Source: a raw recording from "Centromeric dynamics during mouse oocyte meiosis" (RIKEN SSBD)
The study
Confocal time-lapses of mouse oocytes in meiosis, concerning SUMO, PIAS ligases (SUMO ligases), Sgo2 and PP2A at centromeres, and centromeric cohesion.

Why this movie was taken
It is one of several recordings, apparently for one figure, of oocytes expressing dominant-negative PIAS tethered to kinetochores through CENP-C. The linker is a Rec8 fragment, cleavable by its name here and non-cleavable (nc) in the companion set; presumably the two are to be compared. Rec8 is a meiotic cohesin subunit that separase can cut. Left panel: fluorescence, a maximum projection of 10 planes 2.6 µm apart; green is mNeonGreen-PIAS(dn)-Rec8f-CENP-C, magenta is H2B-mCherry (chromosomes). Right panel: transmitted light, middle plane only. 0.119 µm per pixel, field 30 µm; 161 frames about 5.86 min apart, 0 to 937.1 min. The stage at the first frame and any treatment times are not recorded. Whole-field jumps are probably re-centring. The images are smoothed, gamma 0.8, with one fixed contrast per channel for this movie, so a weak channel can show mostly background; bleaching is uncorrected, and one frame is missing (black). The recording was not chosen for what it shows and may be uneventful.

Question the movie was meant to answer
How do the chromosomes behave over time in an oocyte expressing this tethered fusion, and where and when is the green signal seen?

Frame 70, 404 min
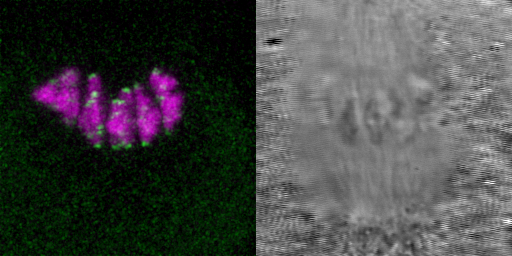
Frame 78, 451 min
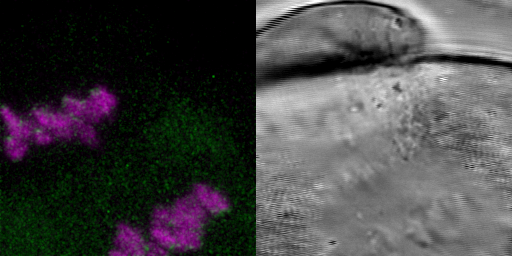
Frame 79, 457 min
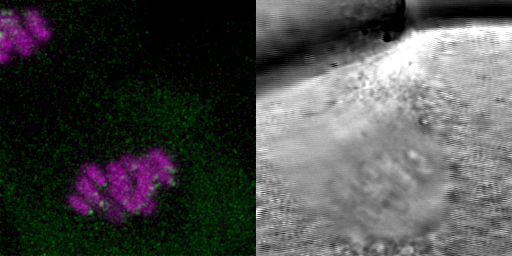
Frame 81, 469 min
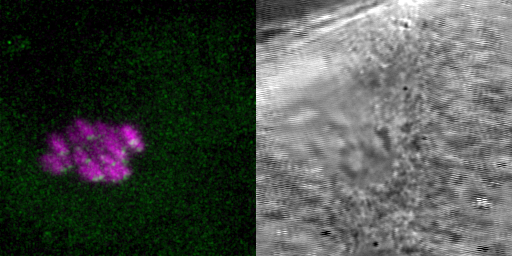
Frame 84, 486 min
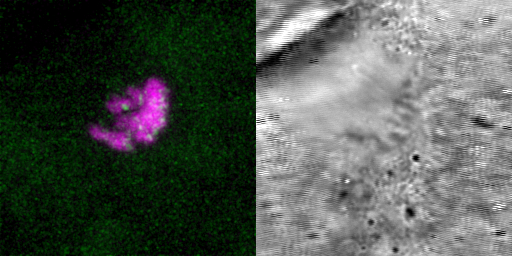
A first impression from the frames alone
Kinetochore fusion signal falls one frame before bivalents visibly separate. Seen: per my notes, PIAS(dn) foci dim by about a third at 445 min while bivalents are still joined; homologues part by 451 min and foci return only to about half their metaphase level. Established: separase cuts arm Rec8 at anaphase I, while Sgo2-PP2A shields pericentromeric Rec8. Inference: a Rec8 linker placed at the outer centromere may be cut in part before chiasmata give way, so part of the tethered pool may lie outside the protected zone. One frame, whole-field movement and depth could also explain it.

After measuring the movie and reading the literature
One egg's kinetochore dots dim before anaphase
In one of four mouse eggs carrying a cuttable linker, the green kinetochore dots dimmed by about a third in the last frame before paired chromosomes parted, but the other three showed no clear drop, and nothing in the movies tests whether the linker had been cut.

First, what is missing or went against the idea. Cutting of the linker was not tested: there is no separase readout, no raw z-stack, and frames are six minutes apart. The drop repeats in none of the three other cleavable oocytes, so the claim kept here is about one oocyte of four.

In that oocyte the drop is in the pixels. Separase cuts Rec8 to release homologues at anaphase I, and this fusion is held at kinetochores through a Rec8 fragment. Focus brightness is 0.288 at frame 76 and 0.188 at frame 77, with bivalents still joined. The step (x0.65) is larger than any of 28 earlier metaphase steps (lowest x0.73); flux falls to 0.67-0.69, and both sides of the plate dim. The foci do not widen. H2B dims by 13% in the same frame, but within this movie that predicts only a small loss of green; the excess is 2.6-2.9 sd, with H2B a weak predictor. Summed green falls less, by 14%.

Across movies, focus brightness in the last joined frame is 0.66, 0.89, 1.02 and 0.91 of the two frames before in cleavable oocytes, and 0.75, 1.02 and 1.00 in non-cleavable ones. By flux only L49 falls 20% or more: 1 of 4 against 0 of 3. The control L14 loses peak while its foci spread and most flux is kept, so it shows that projection images can produce a peak drop without cutting, but does not reproduce L49. One control's identity (L4) is inferred. The group difference is not significant (p 0.11-0.49).

During separation itself, foci relative to H2B fall further with the cleavable linker, p 0.03-0.06. The same comparison gives p 0.06-0.11 without H2B division and 0.09-0.23 by flux, was chosen after seeing the data, and leaves no lasting extra loss.

The maximum projection of planes 2.6 µm apart, smoothing and fixed contrast could have produced the dip, for example if the whole plate shifted between planes as it began to move. I rate that about 45%, cutting around anaphase onset about 40%, and chance or turnover about 15%. Cutting specifically before chiasmata give way, with its implied unprotected outer centromere, I put at 7%.

Even if it is cutting, it would be a new case of a known kind: a chromatin separase sensor in HeLa cells is cut about six minutes before anaphase (PMC4191886). Endogenous centromeric REC8 persists through anaphase I in mouse oocytes (PMC8629431), which does not favour an exposed pool. The source paper was not found, and the record holds no results. Raw stacks sampled under a minute, in both linkers, would decide.

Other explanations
(1) Linker cutting at or minutes before anaphase onset, caught by chance in one six-minute frame (about 40%). For: the only flux fall of 20% or more in the last joined frame is with the cleavable linker (1 of 4 v 0 of 3), and a short window would often be missed. During the first two frames of separation, peak/H2B for N=20 is 0.70-1.02 in cleavable and 1.03-1.25 in non-cleavable oocytes; one-sided permutation p is 0.03-0.06 across N and windows. Against: p is 0.06-0.11 for peak alone and 0.09-0.23 for flux; at N=30 the ranges touch or overlap; post hoc; in telophase peak/H2B is 0.41-0.61 v 0.58 and 0.62 (only two controls, one poorly framed), p 0.20-0.40; 25-40 frames after anaphase cleavable foci are relatively brighter (0.46-0.58 v 0.32-0.39), with no difference after H2B division. The last-joined comparison itself gives p 0.29-0.49 (peak) and 0.11-0.40 (flux). (2) The strict form, cutting of an outer-centromere pool before chiasmata give way, is part of (1): about 7%; order cannot be resolved at 5.86 min. (3) Chance variation, bleaching or turnover (about 15%): slow decline occurs with both linkers, but a single step this large was not seen in L49's earlier metaphase.

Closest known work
Nearest: PMC4191886 (passages opened). HeLa chromatin separase sensor cut about 6 min before anaphase onset, centrosomal sensors 6-12 min before. Same: a tethered separase substrate changing just before anaphase. Differs: mitosis, Scc1 or kendrin substrate, dedicated ratio sensor. Left as new, only if cutting were shown: a Rec8 fragment at mouse oocyte kinetochores in meiosis I. PMC8629431 (passages opened): mouse oocyte arm REC8 goes soon after anaphase I onset, while REC8 between sister centromeres persists and fully disappears only after telophase I; argues against a readily cut centromeric pool, but concerns endogenous REC8. PMC4412405 (passages opened): C. elegans GFP::CPAR-1 loss coincides with homologue segregation and needs separase. PMC9656630 (review, passages opened): cites a live Scc1 sensor showing separase active in metaphase of mouse meiosis I, and a Rec8 sensor needing S482. PMC12436617 (passages opened): chromosome-localised separase sensor in mouse oocytes.

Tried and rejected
Corrected from my first version: I called the dip an artefact and said an uncuttable linker shows a similar one. That held for peak only; by flux 0 of 3 controls drop 20%. Lateral blur as sole cause in L49: not supported (HWHM unchanged, H2B fine contrast not lower). One side of the plate alone going out of depth: not supported (both halves dim), though a shift of the whole plate in z is not excluded. A dip common to cleavable oocytes: not seen (1 of 4). L4 onset first set at frame 101; homologues are apart at 100 (montage), removing an apparent drop. L14 leaves focus after separation, so its telophase was excluded and only its first separation frame used; its late frames (A+25 to A+40) remain in the late comparison. Missing tests: flux in raw z-stacks, sampling under a minute, a separase sensor. view_frames could not open other5.

